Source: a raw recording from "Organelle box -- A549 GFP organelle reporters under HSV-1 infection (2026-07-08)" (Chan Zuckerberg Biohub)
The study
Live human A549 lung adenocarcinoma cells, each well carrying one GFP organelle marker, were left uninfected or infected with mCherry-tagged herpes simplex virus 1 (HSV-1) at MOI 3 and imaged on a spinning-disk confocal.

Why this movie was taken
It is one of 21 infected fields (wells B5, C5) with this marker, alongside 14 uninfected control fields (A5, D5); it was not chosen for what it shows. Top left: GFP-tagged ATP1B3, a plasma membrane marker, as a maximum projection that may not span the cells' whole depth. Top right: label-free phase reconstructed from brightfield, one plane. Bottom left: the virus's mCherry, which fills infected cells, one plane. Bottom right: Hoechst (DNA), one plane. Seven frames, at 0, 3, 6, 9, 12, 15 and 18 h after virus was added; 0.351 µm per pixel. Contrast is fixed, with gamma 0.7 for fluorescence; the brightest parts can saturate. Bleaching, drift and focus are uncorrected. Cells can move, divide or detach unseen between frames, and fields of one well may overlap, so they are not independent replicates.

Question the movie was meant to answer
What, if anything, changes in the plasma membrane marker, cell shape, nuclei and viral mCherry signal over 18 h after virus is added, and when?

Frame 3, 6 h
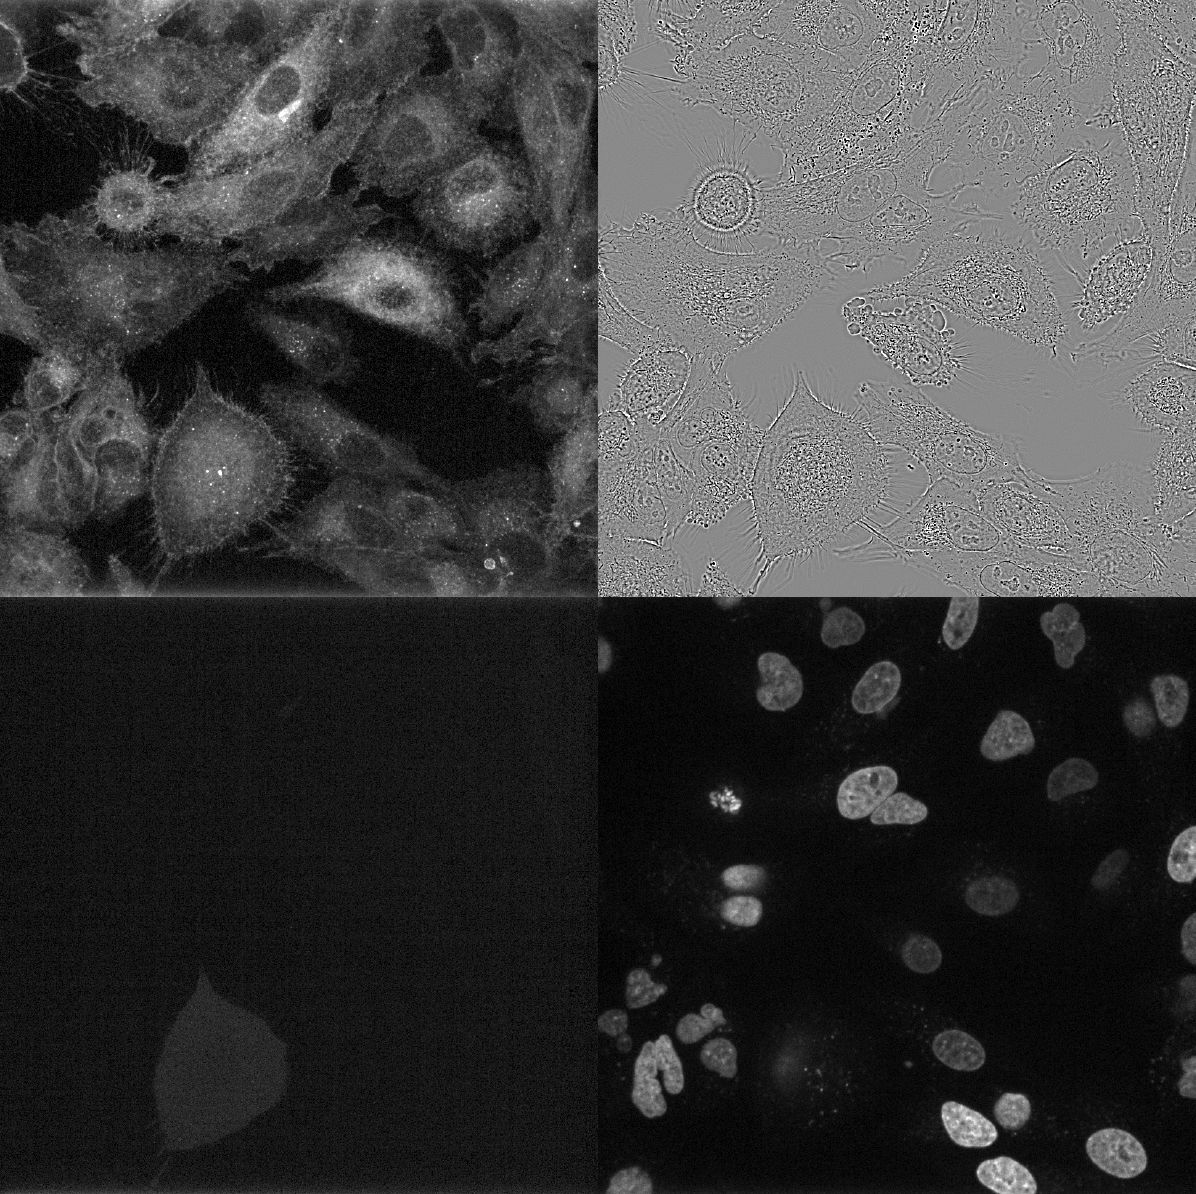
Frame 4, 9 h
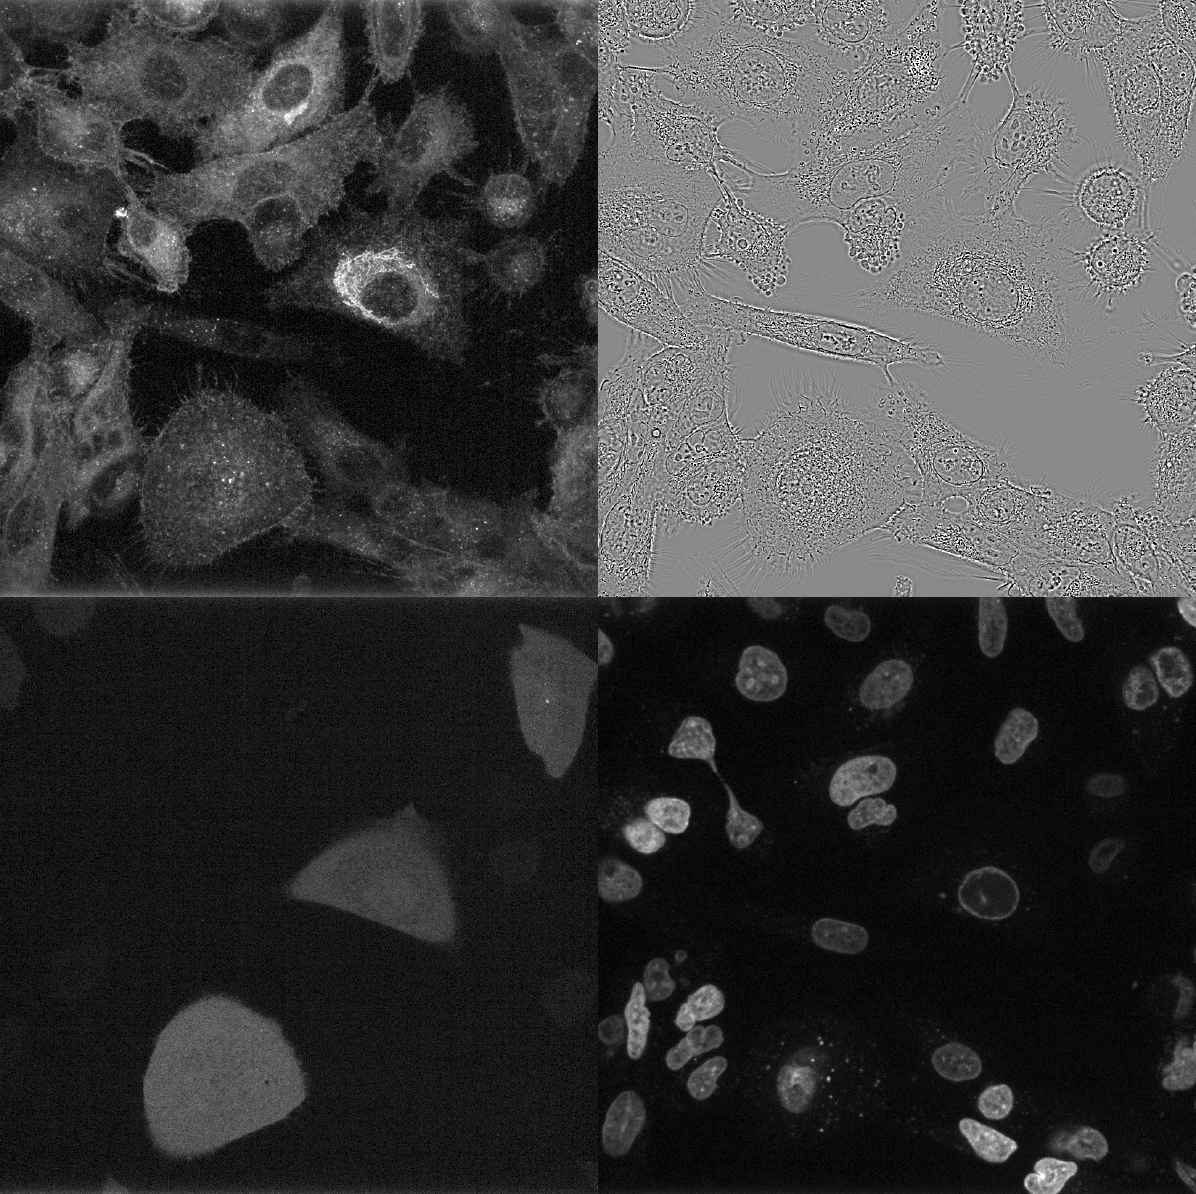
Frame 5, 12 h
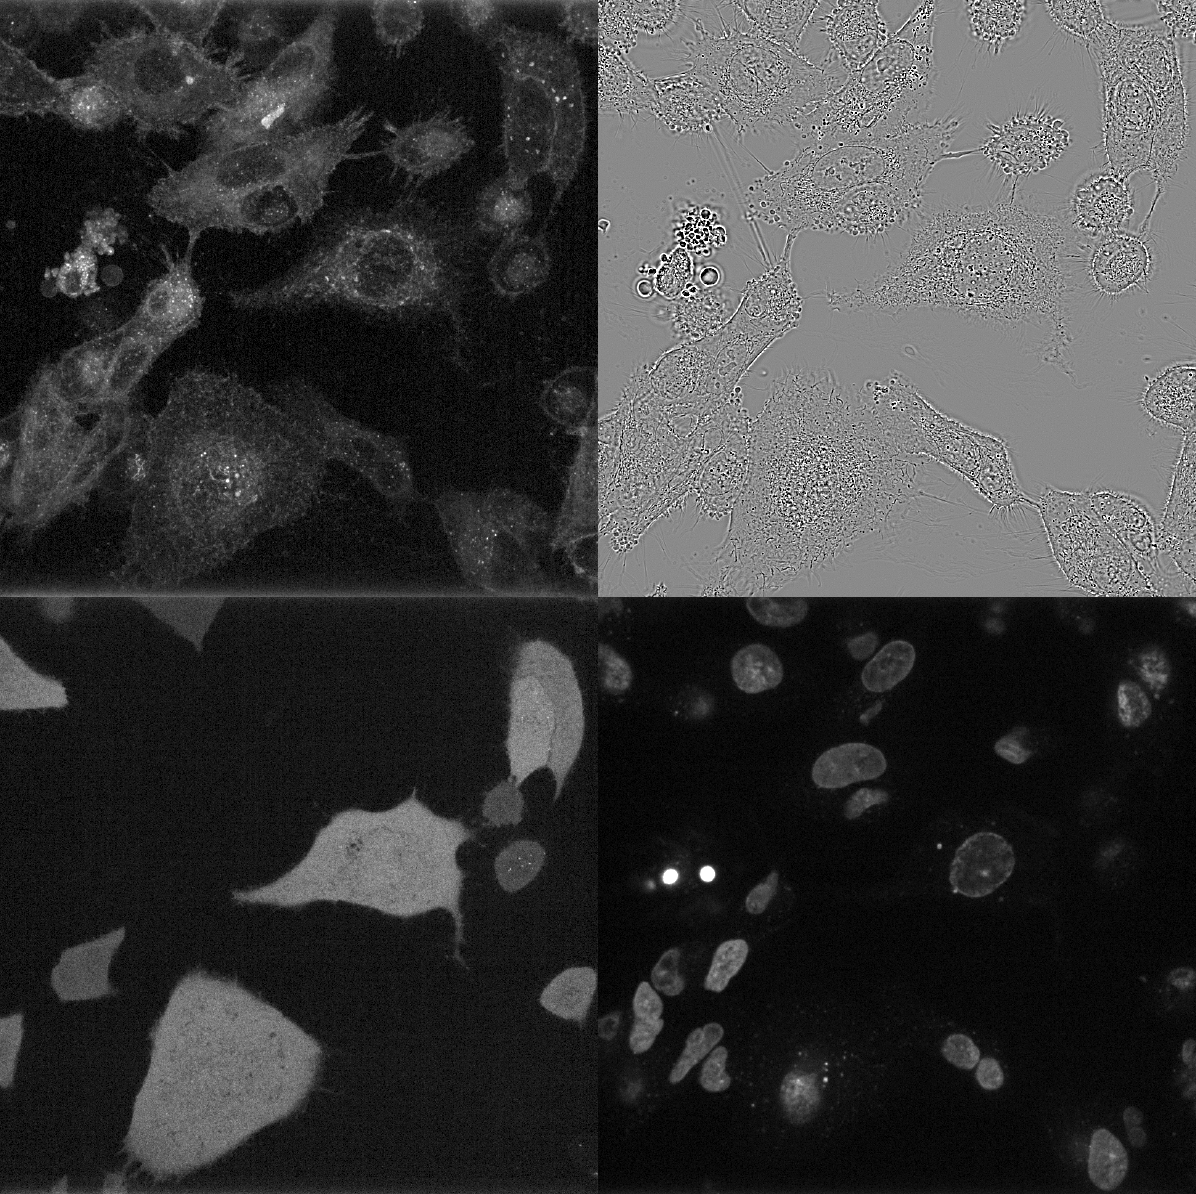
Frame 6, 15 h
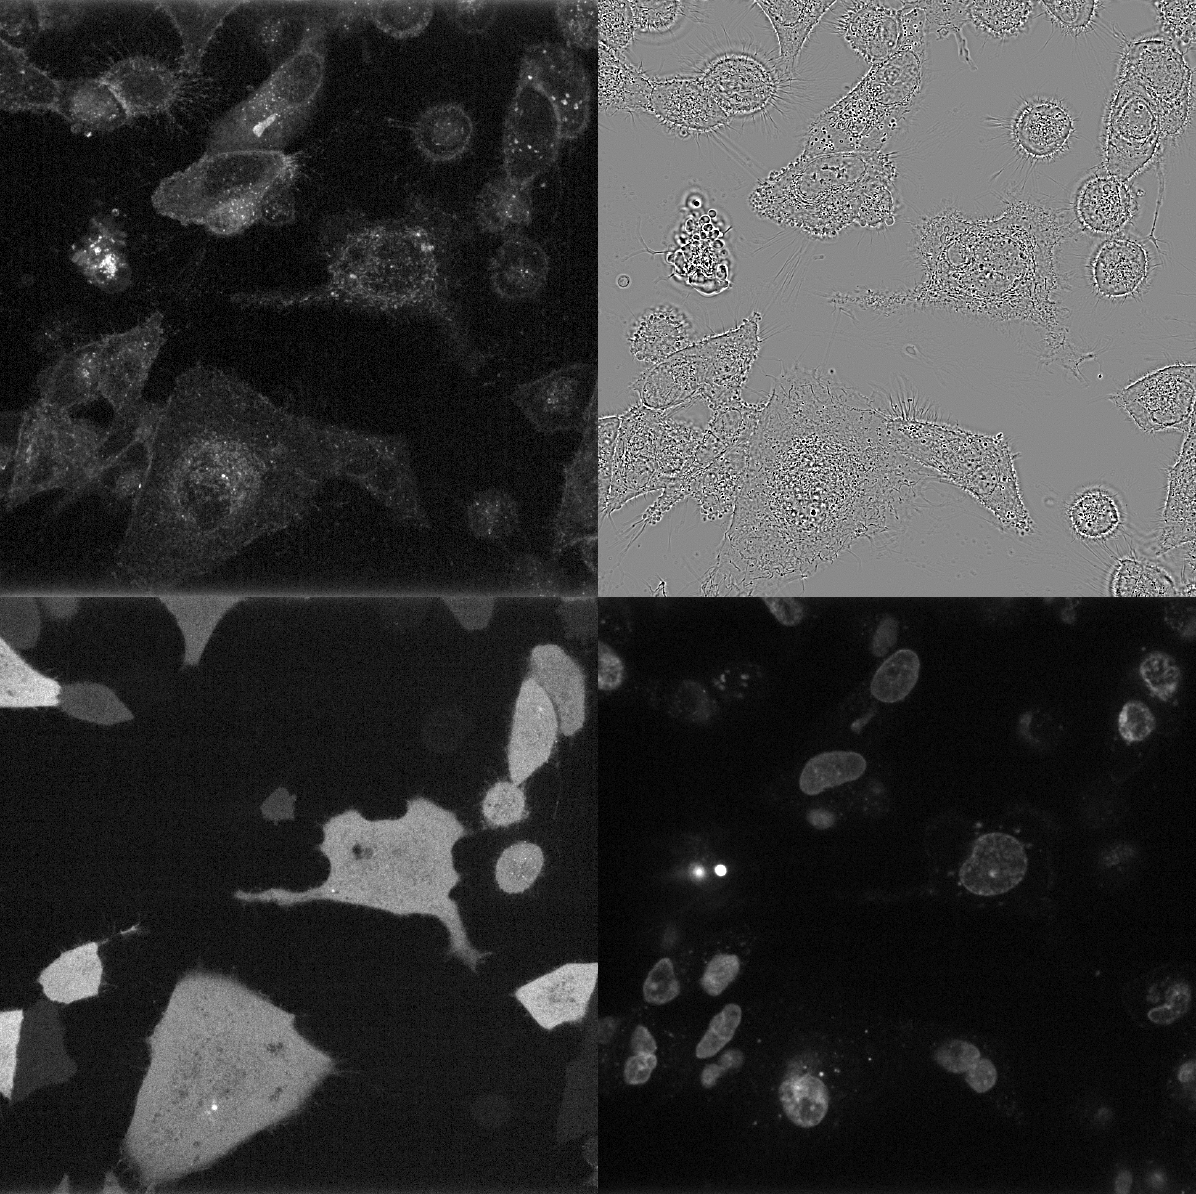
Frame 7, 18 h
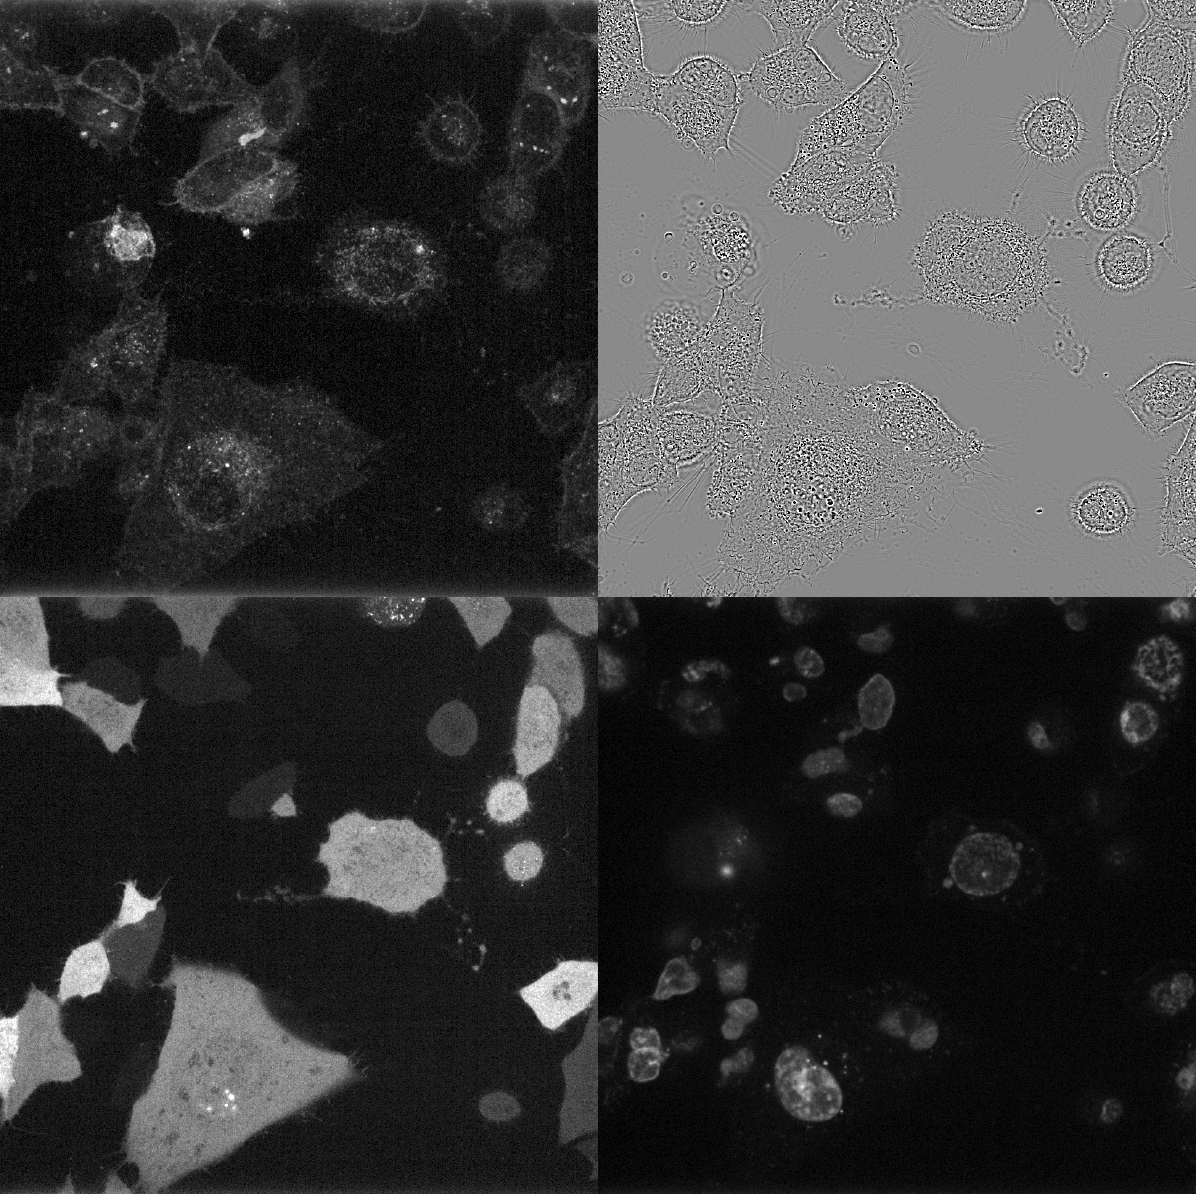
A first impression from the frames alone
Viral reporter level and chromatin emptying are uncoupled between two early infected neighbours. At 9 h the first cell has more mCherry than the central cell, yet only the central nucleus is swollen, round and reduced to a chromatin rim. The first cell's nucleus is still textured at 12 h and only coarsens at 15-18 h. Reporter expression and replication-driven chromatin displacement are expected to follow the same infection. The difference suggests that infections in neighbouring cells follow different programmes, such as strong expression with weak or late genome replication, or nuclei that resist expansion. The first nucleus is out of focus at 6 h and partly so later, which weakens the comparison.

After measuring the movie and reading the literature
Brighter infected cell's nucleus was sliced off-centre
Of two neighbouring herpes-infected cells, the one with more viral red signal at 9 h seemed not to have emptied its nucleus, but that nucleus was blurred and only partly in the single imaged plane, so this pair cannot show whether the two infections really followed different courses.

Herpes simplex virus pushes host chromatin to the nuclear edge as replication compartments grow, and the nucleus swells (PMC6832731). The first reader saw two neighbours out of step: the brighter one at 9 h kept a textured nucleus while the dimmer became a ring. Testing this needs Hoechst z-stacks and a replication marker; neither is in the record. The claim is one pair.

Seen: at 9 h cell A has more mCherry than B (56 vs 39, background about 6), and B is a swollen ring (271 to 369 µm² from 3 to 9 h, rim/centre 2.04). A's lead is gone by 12 h.

Not comparable: at 6-12 h A's nucleus is the blurriest or nearly the blurriest in its field, its outline shrinks and later recovers, and close-ups show only part in plane. Single slices of a tilted or raised nucleus could have produced the contrast. Similarly blurred nuclei that are uninfected or reporter-negative give A's Hoechst-poor value or more in 2 of 11 and 11 of 77 cases, so A's 9 h pattern shows neither emptying nor its absence.

Against a purely optical answer: simulated emptied nuclei cut off-centre have rim/centre below 1 in 38 of 85 cases, but none reaches A's 0.50, which fits a filled nucleus somewhat better (dimensions assumed). At 18 h A, largely in section, keeps thick chromatin between dark areas. A real lag is thus quite possible; different programmes would be a further, untested step. A also began with a larger nucleus and 3.3 times B's summed Hoechst.

In four infected fields, sharp reporter-positive nuclei have large Hoechst-poor holes in 6 of 9, 12 of 16, 13 of 24 and 23 of 38 at 9, 12, 15 and 18 h; sharp reporter-negative ones in 3 of 63, 0 of 42, 0 of 21 and 1 of 13. So presence of reporter and chromatin change go together. Among sharp positives, level hardly ranks emptiness (rho 0.10, n = 87), and the brighter of two is less emptied in 87 of 174 pairs. Without the strict gate a weak positive relation appears (rho 0.19, p 0.01, n = 169). Nuclei recur across frames and pairs, and plane noise would weaken any true relation.

Nearest known result: early-reporter onset weakly predicts late-reporter onset (R² 0.22-0.23, PMC10901367); onset differing by over 3 h is published (PMC5671993). I found no paper, in these searches, matching live reporter level to Hoechst emptying per cell, but this movie does not settle it. Verdict: contrast visible, fair comparison impossible, programmes not shown.

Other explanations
1. Different infection programmes: A expresses strongly but replicates weakly or late (0.12). For: filled-looking slice at 9 h with rim/centre 0.50, coarse chromatin at 18 h. Against or missing: poor focus, no replication marker, A's mCherry lead gone by 12 h.
2. Different starting nucleus (within the 0.45 above). A at 0 h was 369 vs 280 µm² and 27,715 vs 8,457 in summed Hoechst, about 3.3-fold. Could be more DNA, dye uptake or plane; ploidy not measured.
3. Reporter level is not a clock (compatible with all). In field C_5_0 at 9 h, 1 pair with equal net mCherry (about 4): one rimmed (rim/centre 1.91, Hoechst-poor 34%), one filled (0.98, 0%), sharpness 0.64 vs 0.37. The filled one is less sharp, although a rim itself raises sharpness.
4. Saturation, bleaching or whole-field defocus alone (0.05). At 9 h A and B are at grey 91 and 71 in mCherry and neighbours are sharp; whole-field defocus does occur in C_5_0 at 6 h.

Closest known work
NEAREST OPENED: PMC10901367: onset of an early reporter weakly predicts onset of a late reporter in single neurons (R² 0.23) and Vero cells (R² 0.22). Same: two infection readouts loosely linked per cell. Differs: late-gene reporter, not chromatin. PMC6832731 (opened): replication compartment enlargement and chromatin marginalisation are concurrent; nuclei swell (690 µm³ uninfected, 1030 µm³ at 12 h, Vero). Same: B's rim and swelling. Differs: no cell-filling reporter.
LEFT AS NEW: only reporter level against live Hoechst emptying in the same cells, which this pair does not establish.
PMC5161387 (opened): viral mCherry tracks viral gene expression and genome number; no chromatin readout; CMV promoter there, construct here unstated. This argues that reporter level should be informative.
PMC5671993 (opened): mCherry onset differs by more than 3 h at MOI 5; compartment size varies.
PMC10374626 (opened): fixed cells, including A549, with viral proteins but with or without compartments.
PMC7948757 (opened): stages coexist at one time at MOI 3.
PMC5676043 (opened): cell cycle affects infection success.
PMC12153267 (abstract only): late protein level and yield.

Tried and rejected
Withdrawn: my earlier claim that A already had a cavity at 9 h. It exceeded the general control 95th percentile (12%) but not focus-matched nuclei (2 of 11 and 11 of 77).
Rim/centre as the population test: among positives it follows sharpness (rho 0.69-0.88) and hardly mCherry, except ungated at 18 h (rho 0.29, p 0.009) and at gate 0.3 (rho 0.285, p 0.04). Sharpness is raised by a rim, so the gate is partly circular. A check correlations discarded: threshold above 2 included background; 9.5 used instead (uninfected maximum 8.57).
Hoechst-poor fraction: catches B at 9 h (61%), misses B at 15 h (2%).
Segmentation of A depends on method (9 h 258 vs 154 µm²; 18 h 458 vs 226), so its areas are approximate. A and B were followed by eye; no automated tracking.

